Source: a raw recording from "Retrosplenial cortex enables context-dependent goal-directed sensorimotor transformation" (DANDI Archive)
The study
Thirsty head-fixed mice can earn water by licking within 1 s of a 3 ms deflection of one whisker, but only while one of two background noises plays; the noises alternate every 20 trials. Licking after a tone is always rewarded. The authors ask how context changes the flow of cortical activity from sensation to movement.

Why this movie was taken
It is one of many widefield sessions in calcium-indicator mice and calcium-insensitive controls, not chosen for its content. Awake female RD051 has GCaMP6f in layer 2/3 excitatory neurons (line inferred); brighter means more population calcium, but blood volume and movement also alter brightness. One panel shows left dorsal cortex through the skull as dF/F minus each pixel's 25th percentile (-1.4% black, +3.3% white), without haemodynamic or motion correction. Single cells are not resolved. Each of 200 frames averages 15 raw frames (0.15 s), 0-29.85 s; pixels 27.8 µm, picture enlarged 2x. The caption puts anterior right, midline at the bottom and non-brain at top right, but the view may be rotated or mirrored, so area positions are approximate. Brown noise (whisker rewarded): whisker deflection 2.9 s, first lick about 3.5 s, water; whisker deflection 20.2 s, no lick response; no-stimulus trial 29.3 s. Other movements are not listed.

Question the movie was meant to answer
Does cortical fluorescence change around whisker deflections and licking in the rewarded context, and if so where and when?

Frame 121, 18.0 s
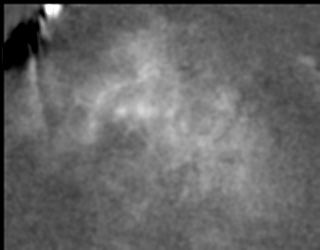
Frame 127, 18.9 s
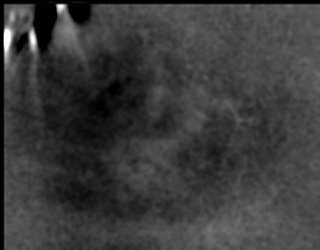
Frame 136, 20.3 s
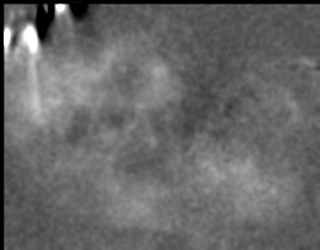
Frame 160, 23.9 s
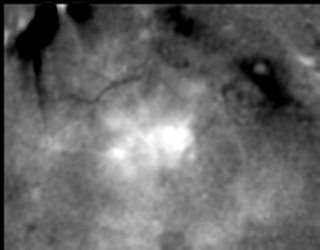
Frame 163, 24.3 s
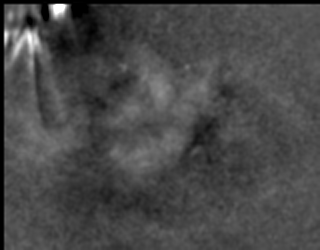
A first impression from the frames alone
One small hotspot flares repeatedly inside the dark phase. Frames and notes: compact flares appear at almost the same place at 15.6, 19.5-19.7, 24.9 and 26.3-26.4 s, each within darkened cortex and lasting a few tenths of a second. A rise also starts near there at 13.5 s. Known: blood absorption normally recovers more smoothly and broadly. Inference: a locally excitable site, perhaps face-related, may restart activity after a network lull, since at 19.8 s activity seemed to pass from it to tongue-jaw cortex. Darkness may also simply make an ordinary flare easier to see.

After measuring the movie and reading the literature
One patch of face cortex repeatedly flares briefly
In one awake mouse, a patch of cortex 1.5-2 mm or more across, between the whisker and mouth areas, brightened for a few tenths of a second four times in one recording, mostly while nearby cortex was dim, but in a second recording of the same animal it brightened just as readily when the patch was not dim.

The claim that this patch belongs especially to the dark phase fails its independent test. In the second session of mouse RD051, compact flares there occurred at 0.053 per dark frame and 0.052 per other frame. Movement frames were not excluded, and face video, spikes and a haemodynamic channel were unavailable, so cause is untested.

The flares themselves are visible. All four named times show brightening at one lateral patch between the mapped whisker and tongue-jaw areas; three are clearly local and start from darkness. They last one or two 0.15 s frames and reach about 1-2%. The 24.9 s event is broad and marginally dark, and the 13.5 s rise is weak. Judged by the surrounding ring at the peak, only one of the four lies in darkness.

The site recurs in the same mouse: the second session has three dark events there, one inspected, and rates four to six times those elsewhere. Its most active dark site, however, lies about 25 px away. Two other GCaMP mice showed none there, though pixels may not match areas.

Calcium is the likely source but not proved event by event. The GFP movies, from one mouse, had no compact dark flare at the site, but two non-dark detections each, and one GFP rise of 1.70% ended a dark epoch 21 px away. Movement is a live trigger: two of four flares precede a movement frame by 0.3 s, and a rim spot is bright around three.

Does it restart activity? The first large rise of a dark epoch fell at the site in 3 of 6 epochs in the main movie and 3 of 11 in the second. Nor is passage to tongue-jaw cortex consistent: the four-event average shows it later by 0.3 s, but single events show it in two of four, and tongue-jaw sometimes flares first.

Processing: averaging 15 raw frames blurs order and duration but cannot create a repeated site. Subtracting each pixel's 25th percentile cannot create transients, but it defines a quarter of frames as below zero, and black clips at -1.4%, so 'dark' is partly a display choice. Thirty-second excerpts cannot give the session rate. Skull imaging cannot separate layers or exclude spread light.

My reading is a frequently active face-area patch in one mouse, made conspicuous by dim surroundings. The nearest paper opened, PMC5401891, already describes somatosensory sources of slow waves towards waking; only the local recurrent patch in a task-engaged awake mouse is left. The source-paper passages read do not report it.

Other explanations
1. Excitable site that restarts activity after a lull. Count: the first large rise of a dark epoch lay within 20 px of the site in 3 of 6 epochs in main (f105, f131, f176) and 3 of 11 in session two (f4, f44, f122), against 13% of disc area. Main shows a dark preference (0.127 against 0.005). Against: session two shows none; cortex went dark again after f105; most epochs in session two start elsewhere. Probability 0.1.
2. Face, nose or lip movement as trigger. For: 2 of 4 flares precede a movement frame by 0.3 s; the rim spot is bright around 3 of 4. Against: 2 of 4 have neither a movement frame at nor just after them. Compatible with the best reading; probability 0.5 as trigger.
3. Blood absorption. Against: 1.2-1.8% reversals in 0.15 s without vessel pattern; the GFP dark phase viewed (f34-49) is vessel-shaped and recovers smoothly. For: one-frame GFP rises of 0.81-1.70% occur as dark epochs end, including +1.70 at (165,96), f161, about 21 px from the site (not checked for movement), so speed alone does not prove calcium. Probability 0.07.
4. Movement or optical artefact. For: 2 non-dark detections at the site in each GFP movie, where a vessel branch lies nearby. Against: smooth blobs, low texture change. Probability 0.08.
5. Epileptiform GCaMP events. Reported ones exceed 10% dF/F and cover large regions (PMC5604087); these are about 2% and local. Probability 0.05.
6. Darkness only makes ordinary flares visible: fits session two, part of the best reading.

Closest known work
Nearest, PMC5401891 (opened, passages): layer 2/3 voltage imaging in mice from anaesthesia to awakening; slow-wave motifs with somatosensory and visual sources; cites active/silent alternation in resting wakefulness. Differs: waves over at least 50% of cortex, anaesthesia to waking. Left as new: a recurrent local face-area patch in one task-engaged awake mouse.
PMC7026117 (opened, passages): spontaneous motifs arising in primary somatosensory areas; limb and barrel, voltage dye.
PMC5174115 (opened, passages): review; slow-wave activity is regional; sleep or light anaesthesia.
PMC7835516 (opened, passages): focal burst onsets after suppression, sites shifting; anaesthetised rats.
PMC7189682 (opened, passages): method mapping dominant slow-wave origins, GCaMP6f mice, anaesthesia.
PMC5604087 (opened, passages): much larger epileptiform events.
PMC12632314 (not opened, abstract only): induced ON/OFF periods in awake mice.

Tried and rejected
- Annulus-darkness detector: overlaps the flare and misses f131; replaced by trace-based events.
- Rise-area map: rises from dim levels are widespread, not hotspot-specific.
- Largest-rise phase test, hotspot share dark against non-dark. Main: R=15 3/12 against 1/40, p 0.034; R=20 3/12 against 6/40, p 0.41; R=25 4/12 against 7/40, p 0.25. Session two: 3/21 against 7/66, p 0.70; 6/21 against 9/66, p 0.18; 7/21 against 12/66, p 0.22. Shares are higher in the dark throughout but only one of six is below 0.05. Another GCaMP mouse (other2) at R=25: 6/18 against 2/24, p 0.057; the other (other3): 0/3 against 4/36.
- Flare-aligned order: main, hotspot peaks at 0 (+0.99), tongue-jaw S1 (+0.56) and M1 (+0.42) at +0.3 s. Single events are mixed: the next-frame rise is at tongue-jaw in 2 of 4 (f131, f176), on the whisker side after f105, and f167 is broad at once. Tongue-jaw flared before the site at f129, and in session two at f173 and f180. The session-two average used f102, f122, f181, not the detector's list. A consistent route is rejected.
- 13.5 s and f136 rejected as series members.
- Withdrawn from my first version: 'no skull-edge movement at the flares', and 'GFP dark phases last 1 s or more' (they range from about 0.15 to 1.8 s at the threshold used).
- Not run (no calls left): movement-excluded rates, a pixel-matched site in other mice, a check of GFP f161.

